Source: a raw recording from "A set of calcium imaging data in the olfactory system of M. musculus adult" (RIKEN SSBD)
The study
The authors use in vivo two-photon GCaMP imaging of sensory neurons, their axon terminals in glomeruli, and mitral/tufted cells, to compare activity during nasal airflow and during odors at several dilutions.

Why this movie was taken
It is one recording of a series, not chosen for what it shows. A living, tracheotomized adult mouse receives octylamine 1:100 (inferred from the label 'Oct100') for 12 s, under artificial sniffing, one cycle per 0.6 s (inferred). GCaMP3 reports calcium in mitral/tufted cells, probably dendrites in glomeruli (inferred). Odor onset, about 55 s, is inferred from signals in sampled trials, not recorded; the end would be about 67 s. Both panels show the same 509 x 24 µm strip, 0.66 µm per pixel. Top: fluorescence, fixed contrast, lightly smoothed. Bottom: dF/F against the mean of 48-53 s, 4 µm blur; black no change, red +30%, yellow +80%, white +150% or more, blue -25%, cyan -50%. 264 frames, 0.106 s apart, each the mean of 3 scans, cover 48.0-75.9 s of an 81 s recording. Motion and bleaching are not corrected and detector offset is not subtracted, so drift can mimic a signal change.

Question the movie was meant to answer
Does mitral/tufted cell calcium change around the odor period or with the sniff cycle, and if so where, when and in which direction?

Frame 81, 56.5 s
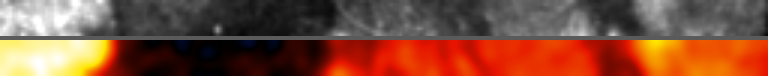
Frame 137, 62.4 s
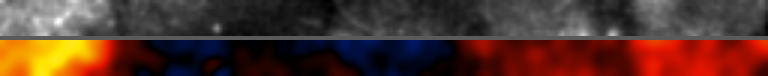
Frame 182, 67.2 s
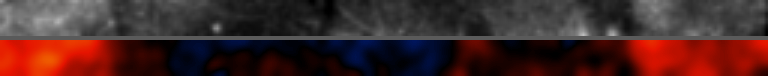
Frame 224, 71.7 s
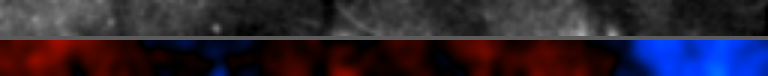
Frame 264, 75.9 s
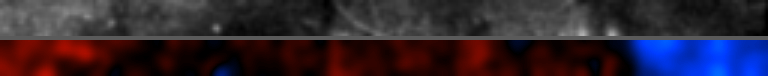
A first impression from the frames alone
Mitral/tufted tufts go from odor excitation to lasting silence below their resting troughs, and lose their airflow rhythm. Frames: after a last sniff peak near 67.1 s (about +30%), GCaMP3 signal crosses the reference near 67.5 s, settles about 22% below it and stays flat to 75.9 s. Before odor the sniff troughs reached only about 8-9% below the mean. Losing sniff bursts alone, for a sniff or two, would therefore leave the cells near trough level. Established: slow GCaMP3 decay means calcium does not clear fully between sniffs, so some of the extra fall may be clearance. Inference: these tufts also held tonic calcium activity that odor exposure switched off for at least 8 s, through sensory desensitization (including loss of airflow sensitivity) or glomerulus-specific inhibition. Adjacent inner right tufts still follow the sniff, so airflow persists. Earlier notes report the same drop in repeats of this odor.

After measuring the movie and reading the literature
Smell's end silences one airflow-driven bulb patch
In all four trials of one imaging field, when a 12-second smell ended, a patch of the mouse smell centre that had pulsed with every artificial sniff went flat until the excerpt ended about 8 seconds later, and the loss of its sniff bursts is enough to explain how far its signal fell.

Tests that would settle the cause (airflow off, blank air, sensory axons, blockers) are unavailable, and all movies are one field with one odor. Within that limit the observation holds in 4 of 4 trials.

Before odor, tufts in the far-right patch pulse with each artificial sniff. Octylamine excites them and they pulse more strongly. After odor ends they go flat within about a second, at -17 to -24% of the pre-odor mean, against pre-odor minima near -9 to -10% in the main movie. The rhythm falls from 6.3-7.3% to 0.04-0.49%, inside the range found at non-sniff frequencies in 16 of 16 region-windows. The fall has the patch's outline, landmarks stay put, and the next file starts at similar brightness, so it appears to recover between trials of unknown spacing.

The first reader argued that sniff loss alone would leave the cells near trough level, so that tonic activity must also have stopped. The numbers do not require that. Signal falls at odor end with a time constant near 0.4 s, while a sniff lasts 0.6 s; the normal fall between sniffs has a similar apparent constant, 0.34-0.55 s, when measured above the post-odor floor. The cells never finish clearing between sniffs. Reversing the decay gives minimum pre-odor drive of -0.21 to -0.54 of its mean in 8 of 8 trial-regions. Simulations with no tonic drive give -0.16 to -0.41; with half tonic, 0.28 to 0.40. The weak point is that the time constant comes from the event itself: at 0.25 s, up to a fifth of mean drive could be tonic.

Why the bursts stop is untested. Air has not stopped, since the middle patch is rhythmic in 8 of 8 post-odor windows and the inner right in 7 of 8. Against a simple glomerulus-specific reading, the inner right rhythm drops to 27-45% at first and changes phase, the middle rhythm did not exist before odor, and the left patch passes in only 4 of 8. Altered flow, or lingering odor, therefore remains open beside sensory after-suppression and bulb inhibition. Sensory exhaustion must also face an 11% sniff response in the last seconds of odor.

The nearest paper opened, PMC8059884, links suppression below baseline to lost glutamate drive. What is left as possibly new is an airflow rhythm abolished for at least 8 s after excitation. The likely source paper was not readable and may plot these traces. I rate this a clean, repeatable, narrow new case of post-excitatory suppression.

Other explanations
1. Tonic activity also switched off (first reader): not required, 8 of 8 trial-regions; a substantial tonic part about 15-20%, dependent on tau.
2. Airflow stopped: about 3%, since middle (8 of 8 windows) and inner right (7 of 8) keep a rhythm. Airflow weakened or reshaped at odor switching, with this patch below threshold: about 17%. For: inner right drops to 27-45% just after odor and shifts phase; the middle patch's rhythm was absent before odor, so it may be lingering odor rather than pure airflow; left passes in only 4 of 8. Inner right is thus the only neighbour airflow-driven both before and after. Against: farR and inner right had similar amplitudes before odor, yet farR falls below 8%.
3. Focus, drift or bleaching: about 2%; patch-limited, same in 4 of 4, pre-odor brightness back in each file (farR1 gray 39.6-44.1). FarR itself registered about 2 enlarged px off, r 0.86-0.89, probably from dimming.
4. Sensory neurons desensitized or after-suppressed: about 45%. Against: the rhythm is still larger than before odor in its last seconds.
5. Inhibition by neighbours or by low lingering octylamine: about 33%. For: the middle patch rises at once (68-68.6 s, +3.8 to +10.1%), inner right later (70-73 s, +9.8 to +28.8%). Against: the inner right rise lags the fall and its size differs threefold between trials while the farR depth varies little.
(2-5 compete over why the drive stops; 1 concerns how deep it falls.)

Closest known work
Nearest: PMC8059884 (opened, passages): M/T calcium suppression is usually accompanied by glutamate falling below baseline, read as lost excitatory drive, possibly OSN adaptation. Same: sub-baseline suppression explained by lost drive. Differs: suppression scored from odor onset to 0.5 s after offset; the passages read do not show an airflow rhythm abolished for seconds after excitation. That is what is left as new.
PMC13116878 (opened, passages): resting glomerular calcium depends partly on airflow and falls on nostril plugging; not a post-odor effect.
PMC4585128 (opened, passages): 30 s of odor cuts later odor responses to 70% at 1 min, recovery by 6 min, attributed in its title to reduced peripheral input; odor responses, not airflow drive or resting floor.
PMC6397952 (opened, passages): M/T spiking signals concentration decrements, and these responses do not recover by the next sniff as increments do.
PMC8474650 (opened for key words): input/output odor adaptation; no undershoot in the passage returned.
PMC3098702: tried, unavailable.

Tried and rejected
Substantial tonic component: not needed in 8 of 8 trial-regions; simulated 25% and 50% tonic drive was detected by the same measure. Global dimming or drift: quiet zone and landmarks stable. Complete airflow stop: neighbours rhythmic. 'Neighbours simply still follow the sniff': rejected as too strong, inner right weakens and shifts phase. Gray-panel percentages not used as dF/F, black point unknown. No direct match in searches 9, 12, 15, 18, 19, 24.
Processing: averaging 3 scans per frame (0.106 s) damps a 1.67 Hz rhythm only slightly and equally before and after, so cannot abolish it; the 4 um blur mixes only edges; the fixed 48-53 s reference sets zero but not the drop, since the gray panel halves too; subtracting no detector offset makes true dF/F larger, not smaller; 8-bit colour steps are about 0.1%. The excerpt cuts at 75.9 s, so 'lasting' means at least about 8 s only.

